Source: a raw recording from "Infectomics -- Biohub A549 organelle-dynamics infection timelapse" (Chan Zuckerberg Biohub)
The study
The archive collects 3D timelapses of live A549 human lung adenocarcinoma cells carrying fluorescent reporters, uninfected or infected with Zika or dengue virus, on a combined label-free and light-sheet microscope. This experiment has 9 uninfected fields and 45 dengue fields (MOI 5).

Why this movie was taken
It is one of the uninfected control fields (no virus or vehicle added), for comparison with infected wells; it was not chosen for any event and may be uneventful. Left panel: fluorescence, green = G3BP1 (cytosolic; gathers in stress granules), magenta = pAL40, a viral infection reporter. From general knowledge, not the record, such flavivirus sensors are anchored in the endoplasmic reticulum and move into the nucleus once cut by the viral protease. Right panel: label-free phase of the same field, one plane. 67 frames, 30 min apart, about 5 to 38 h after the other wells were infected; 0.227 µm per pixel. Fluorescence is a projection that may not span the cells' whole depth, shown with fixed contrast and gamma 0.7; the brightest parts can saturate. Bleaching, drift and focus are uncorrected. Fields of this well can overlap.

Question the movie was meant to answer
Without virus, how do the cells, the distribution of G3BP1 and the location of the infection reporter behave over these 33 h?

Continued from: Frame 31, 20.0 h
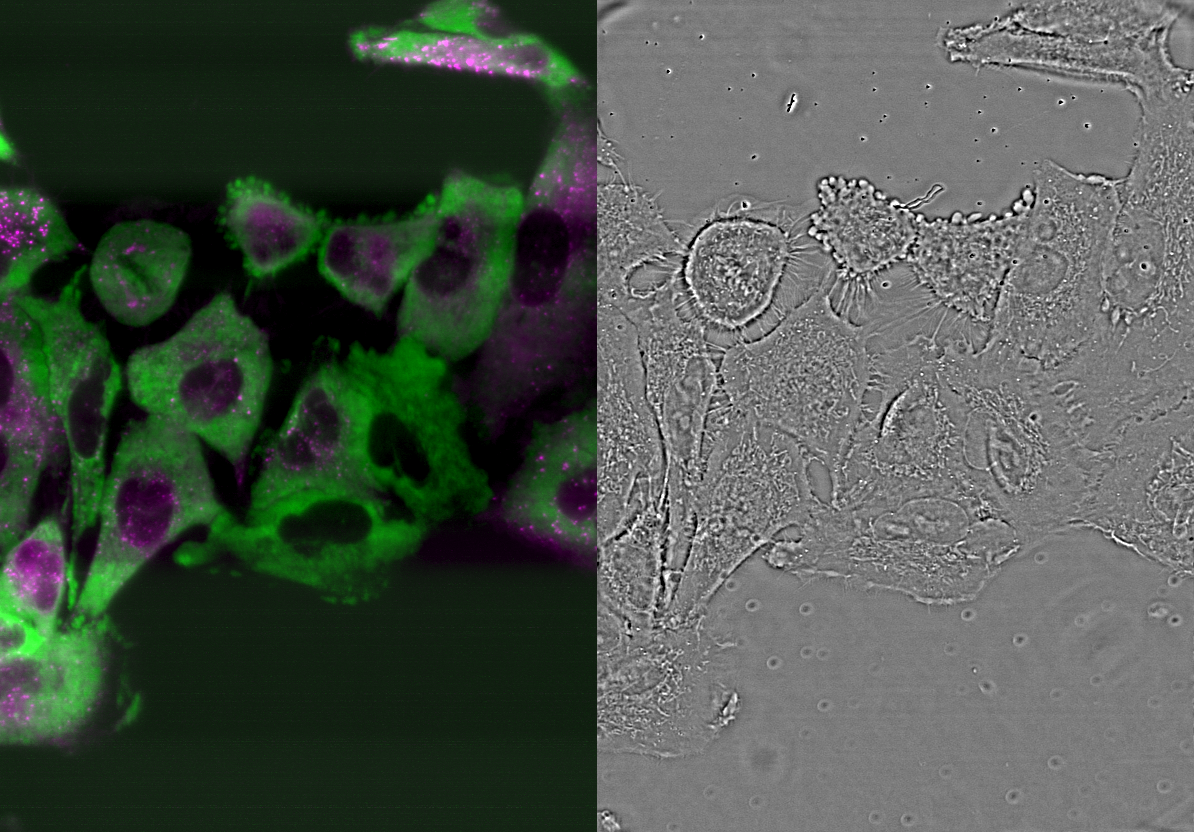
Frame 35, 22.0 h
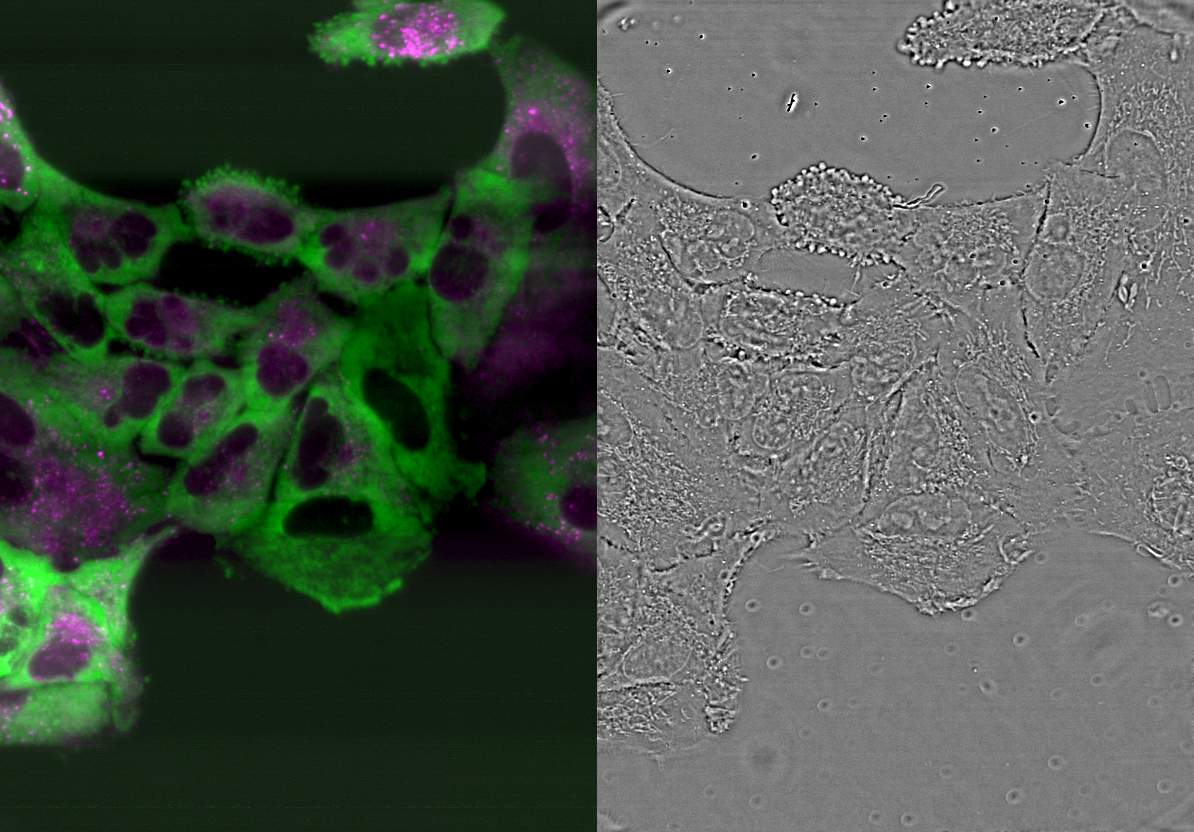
Three more cells divide: the rounded upper-left cell splits by 20.5 h, confirming its metaphase, just as the two central cells that had circled each other contract and lose their nuclear boundaries. Their irregular G3BP1-excluding centres are probably chromosomes in prometaphase or metaphase. By 21.0 h they have become four daughters with rebuilt nuclei, so cleavage and envelope reassembly took about 30 min. Both mothers' nuclei were hazy with pAL40 just before entry, perhaps because the cells were already thickening.

The daughters respread and largely close the central gaps by 21.5 h, while a broad pAL40-rich cell spreads in from the left. As the new nuclei enlarge, many become lobed and much of their pAL40 haze clears, leaving signal beside or between the lobes. The earlier pair follows the same course. Flattening, dilution or export could explain this, arguing against lasting post-mitotic retention.

At 22.0 h, two respread daughters bleb again, and the uppermost pAL40-rich cell contracts and blebs. G3BP1 forms no granules.

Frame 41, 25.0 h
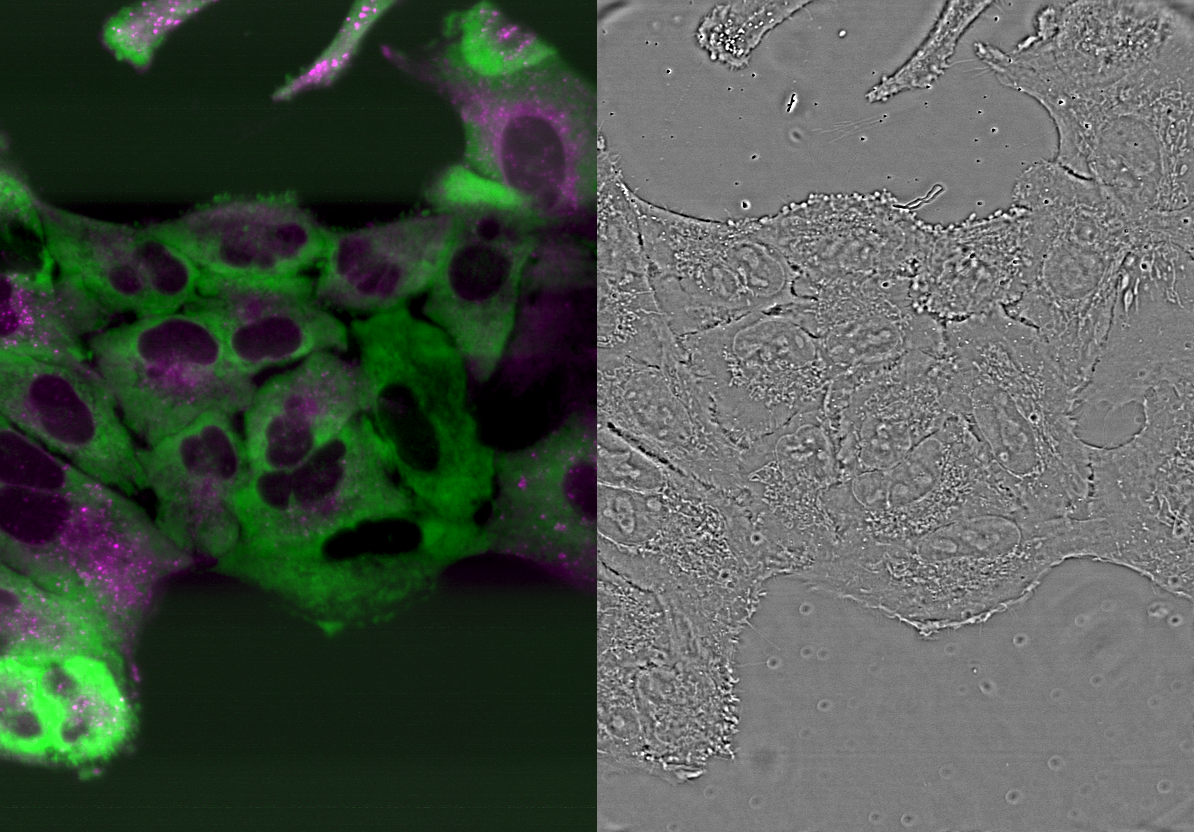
The island is settling after its burst of divisions: daughters respread, close the remaining upper gap by about 23.0 h and knit together, with no clear new mitosis. Blebbing subsides in one upper daughter but returns in another by 25.0 h, so it is intermittent rather than a sign of death. Two nuclei from the recent divisions round into smooth ovals, each outlined by a thin pAL40 rim that fits reporter held in the nuclear envelope, with the rest gathered in a cluster beside the nucleus; others stay deeply cleft. Post-mitotic lobing is therefore reversible, but not uniformly.

The broad pAL40-rich cell pushes toward the lower gap, its puncta concentrating on that side. Below it, crowded cells appear to swap places around 23.0–23.5 h: a G3BP1-rich cell takes the outer edge, then compacts, with several rounded nuclei or lobes at its centre. Its G3BP1 brightness may reflect thickness, and saturation could hide granules; elsewhere G3BP1 is diffuse.

Above the island, a second puncta-rich strand lies beside the uppermost stretched cell by 23.5 h. The two separate by 24.5 h. The lower has become a thin spike ending in retraction fibres and is gone by 25.0 h, so it was probably a trailing tail pulled in; the other persists. By 25.0 h a third puncta-bearing cell end pushes in from above, farther left.

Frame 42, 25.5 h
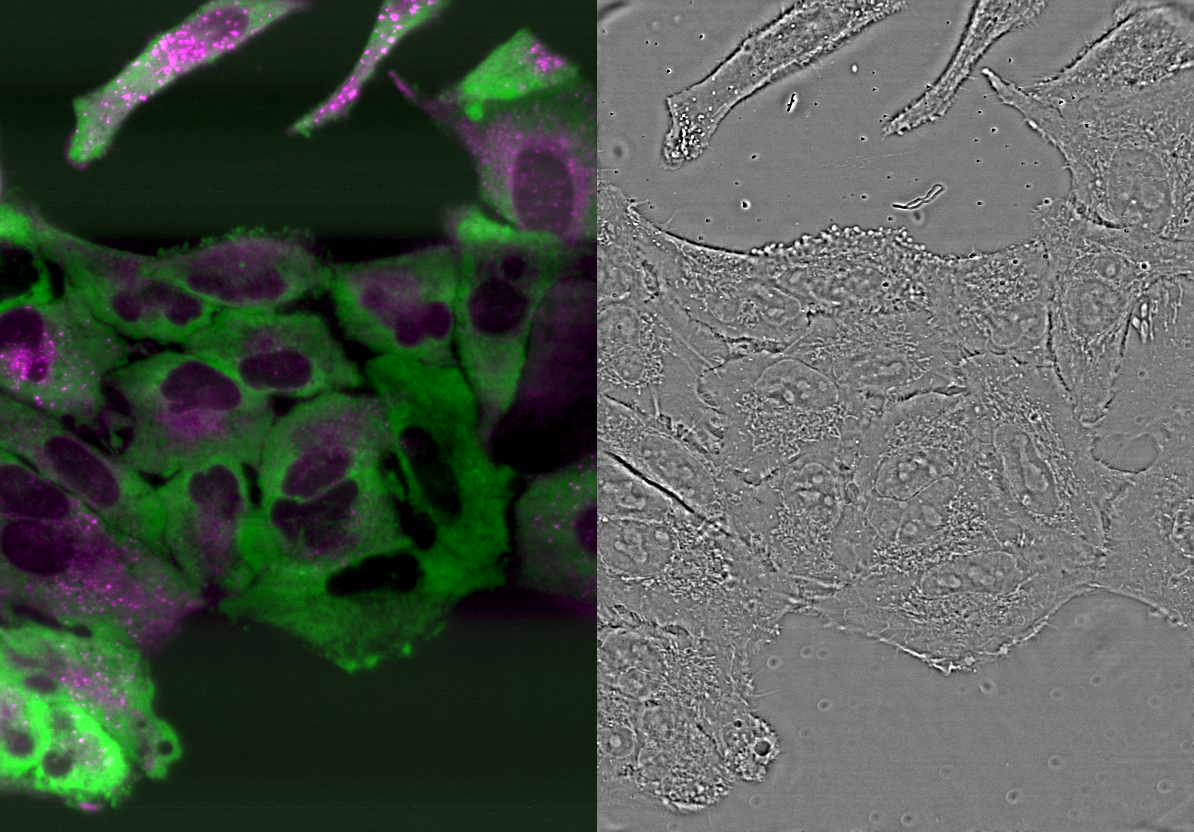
The puncta-bearing end that had just pushed in above the island belongs to an intact migrating cell: its nucleus now enters view, and its end advances about 15 µm toward the island beyond the shared shift of the field. Its pAL40 puncta mass between the nucleus and the extending end, resembling the island's earlier migrating leader and fitting vesicle transport into the protruding side. The neighbouring puncta-filled strand, left from the earlier separation, remains as a slender spindle. The island itself shifts by about 7 µm almost as one, together with its retraction fibres, and so do cells elsewhere on the plate, so this is sample drift rather than collective migration.

Beside the compact G3BP1-rich cell, its puncta-bearing neighbour pushes out a lobe holding round, G3BP1-excluding vacuoles, which may be macropinosomes, though a bleb could enclose similar vacuoles. The upper daughter that was blebbing at 25.0 h has smoothed and flattened, while blebs persist along its neighbour's edge, so blebbing here is still reversible. Small gaps open between some central cells.

G3BP1 stays diffuse, and nuclei show no clear sustained pAL40 gain.

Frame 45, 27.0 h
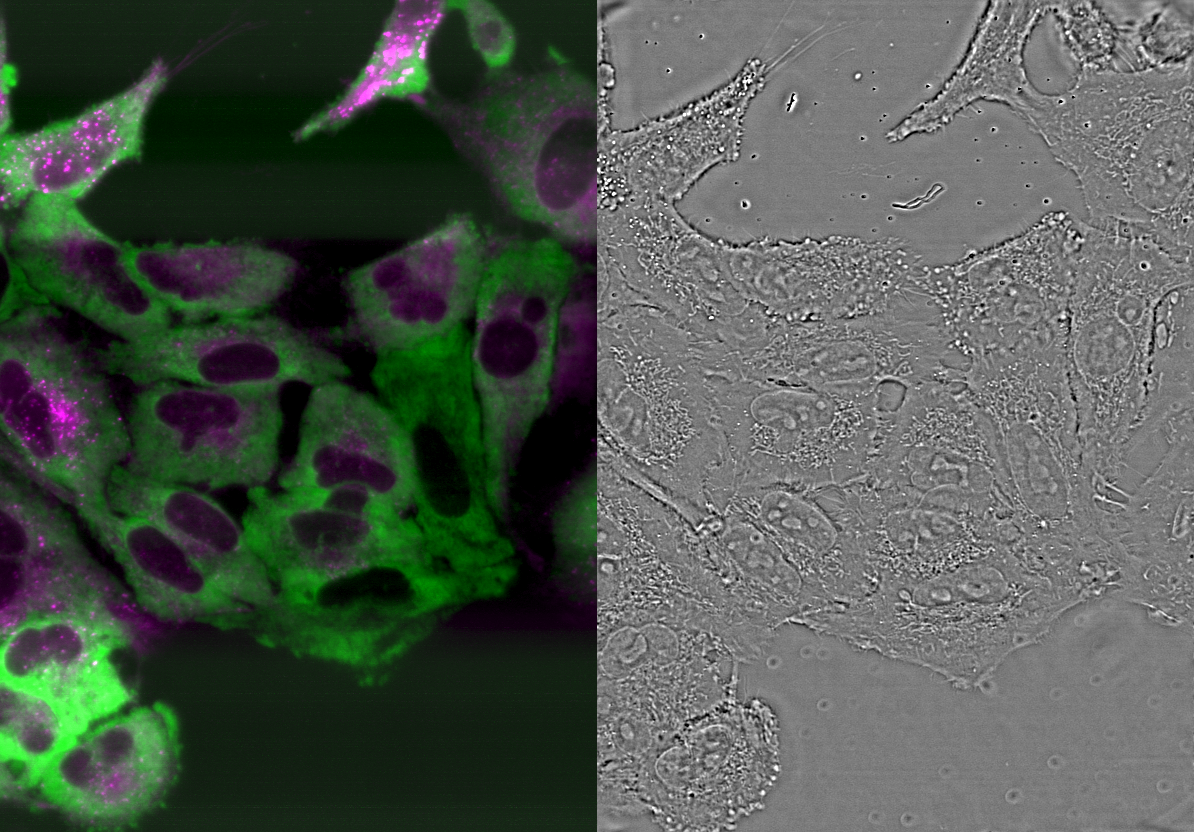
The migrating pAL40-rich cell joins the island: its front meets the upper-left cells by 26.0 h, its nucleus follows, and its rear narrows and pulls in by 27.0 h, leaving retraction fibres. Contact probably weakens its front-rear polarity, because puncta once massed ahead of the nucleus now scatter around and across it. Its nuclear haze is therefore hard to separate from signal above or below.

At the upper right, the cell with the G3BP1-rich edge rounds into a sphere by 26.5 h. Two compact bodies replace it by 27.0 h, one with a small nucleus, so it probably divided within 30 min. Its G3BP1 nearly vanishes while round, probably because most of it lies outside the projected depth.

The vacuolated lobe at the lower left is absorbed by 26.0 h, and that cell then compacts and separates from its bright neighbour. A lobed central nucleus smooths into an oval by 26.5 h, while gaps between central cells widen. G3BP1 shows no clear granules.

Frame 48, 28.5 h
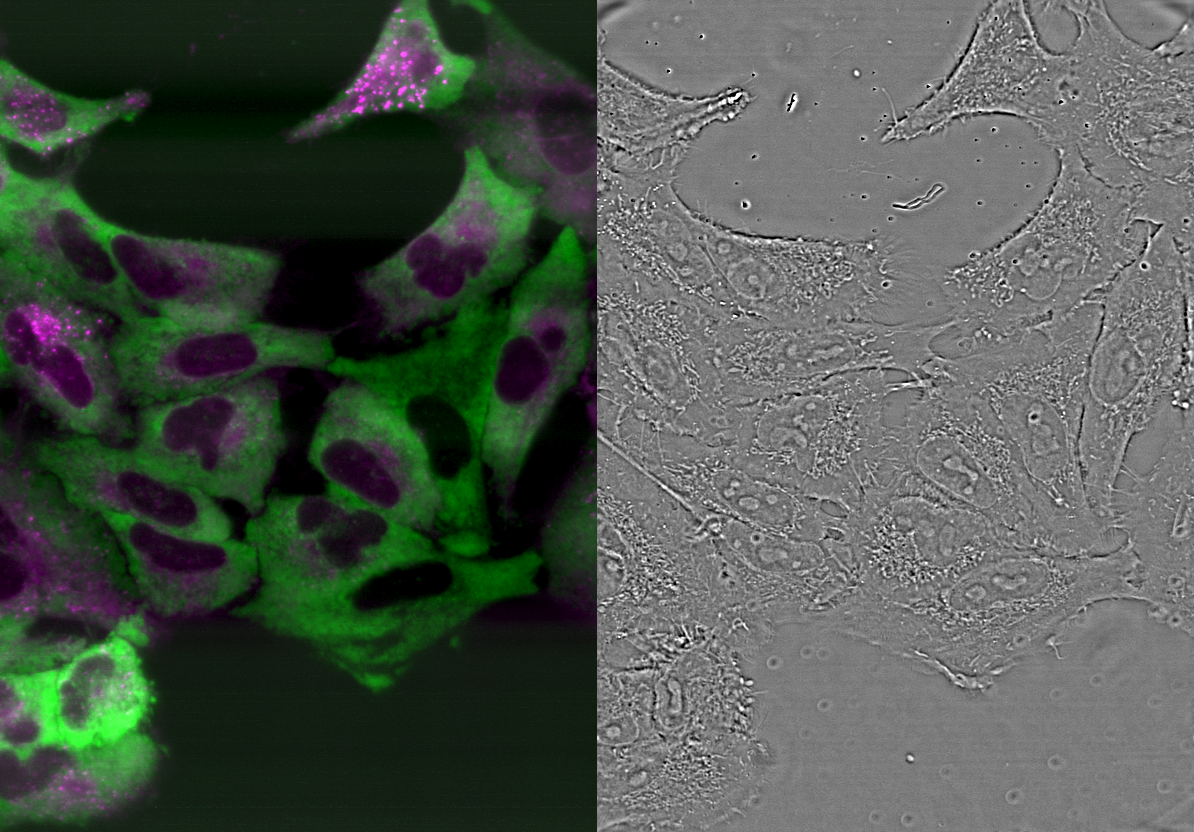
The island keeps loosening and remodelling without visible stress, and its nuclei prove strikingly pliable. In the central G3BP1-rich cell, an oval and a smaller round compartment give way to one lobed nuclear outline by 27.5 h, smooth somewhat at 28.0 h and indent again at 28.5 h. Such reversible reshaping suggests cytoskeletal forces or neighbour pressure on a compliant envelope, though overlap could exaggerate it. The nucleus above smooths into an oval, while the two beside them are now divided by a clear cell boundary.

The upper right-hand cell pulls away from the upper-left pair and stretches toward its outer neighbour, probably led by new adhesions there. The rounded bodies beyond it have flattened, supporting division. At the far left, pAL40 puncta swing from beside to above the cleft nucleus, perhaps following the centrosome.

The migrating pAL40-rich cell appears to withdraw leftward; whether it or another cell occupies its tail at 28.5 h is unclear. The bright lower-left cell compacts and blebs. G3BP1 otherwise stays diffuse, and pAL40 shows no sustained nuclear gain.

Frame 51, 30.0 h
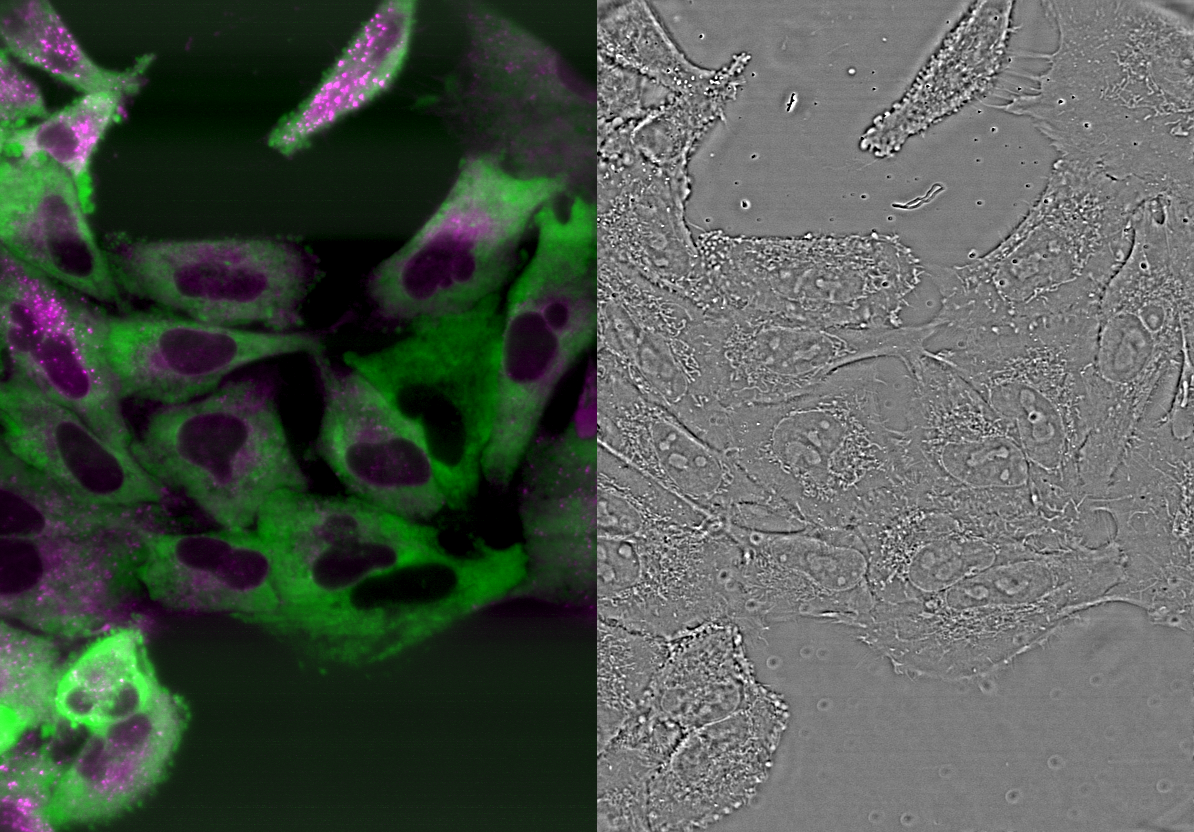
The island's edge is being reorganised by cells wedging in and pulling free. At the upper left, a cell sends a G3BP1-filled process along the paired cells by 29.0 h. By 29.5 h a puncta-rich cell body with a nucleus sits there, and the pair separates: the right-hand member moves toward open substrate with a ruffling or blebbing front. The uppermost pAL40-rich cell keeps its broad attachment until 29.5 h, then releases it and narrows into a spindle by 30.0 h, leaving retraction fibres; contraction probably outpulled its adhesions on that side.

Centrally, two stacked cells slide apart, and the pAL40-rich cell to their left spreads into the space, bringing puncta with it. The lower G3BP1-rich cell broadens its pointed margin into a thin fan.

The bright lower-left cell extends a spike at 29.0 h, retracts it and compacts. Its elongated nucleus gives way to two rounded compartments, through lobing or rotation, with no visible mitosis. Its thickness and near-saturated G3BP1 limit granule detection; elsewhere G3BP1 stays diffuse, and nuclear pAL40 does not clearly rise.

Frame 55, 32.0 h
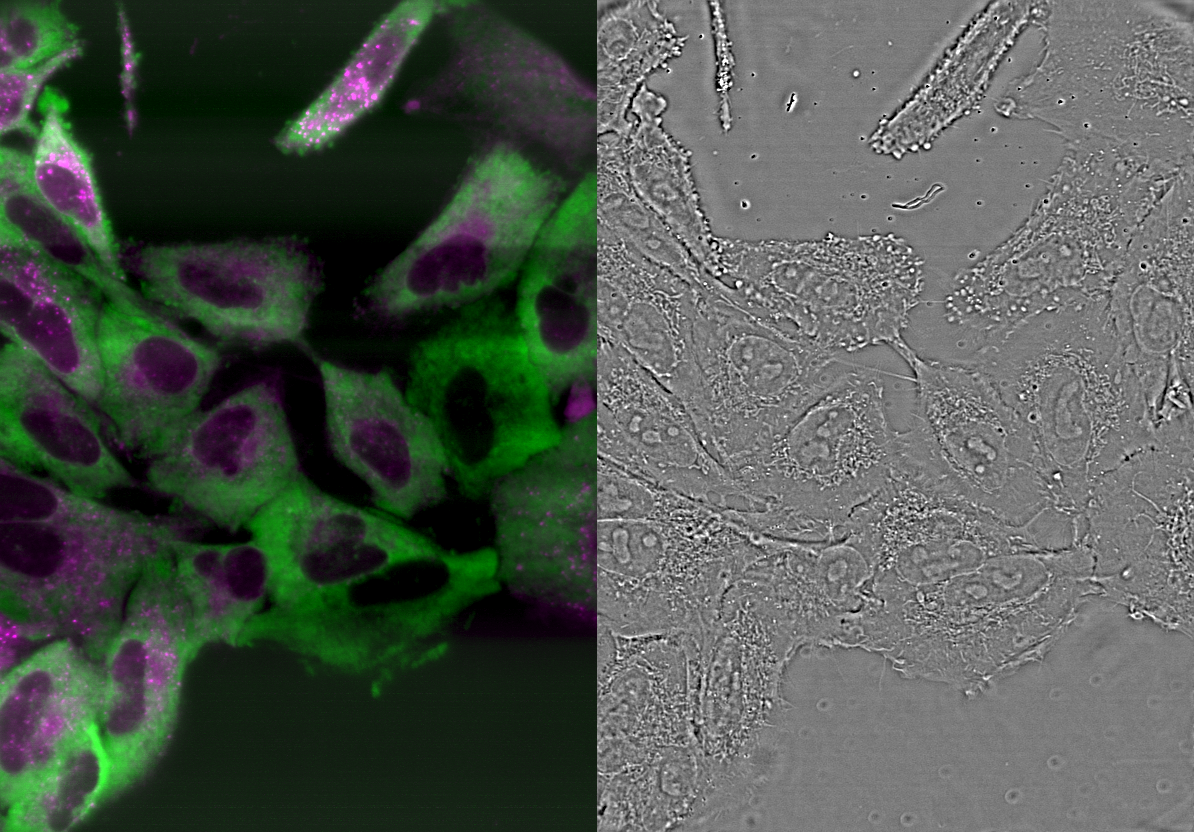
The lower-left cells respread and trade places, turning a compact cluster into a continuous edge. The puncta-bearing cell swings around its bright G3BP1-rich neighbour between 30.5 and 31.5 h, extends toward the island and meets it by 32.0 h. The bright cell slides outward, and its G3BP1 dims over most of the body as it flattens, leaving a bright sliver at the contact. That supports thickness as the source of much of its brightness, and the newly visible cytosol shows no clear granules.

At the upper left, a puncta-rich cell rounds and blebs at 30.5 h with its nucleus still visible, then respreads into a spindle without visible division; probably it briefly lost adhesion. The process beside it thins to a puncta-filled strand, probably the trailing tail of a cell leaving view.

Inside the island, a pointed tail retracts, the stacked pair separates further and the central gap lengthens, so adhesions yield to contraction while the outer edge closes. The central nucleus becomes more cleft and slightly hazier with pAL40, possibly from overlying cytoplasm; other nuclei show no clear gain.

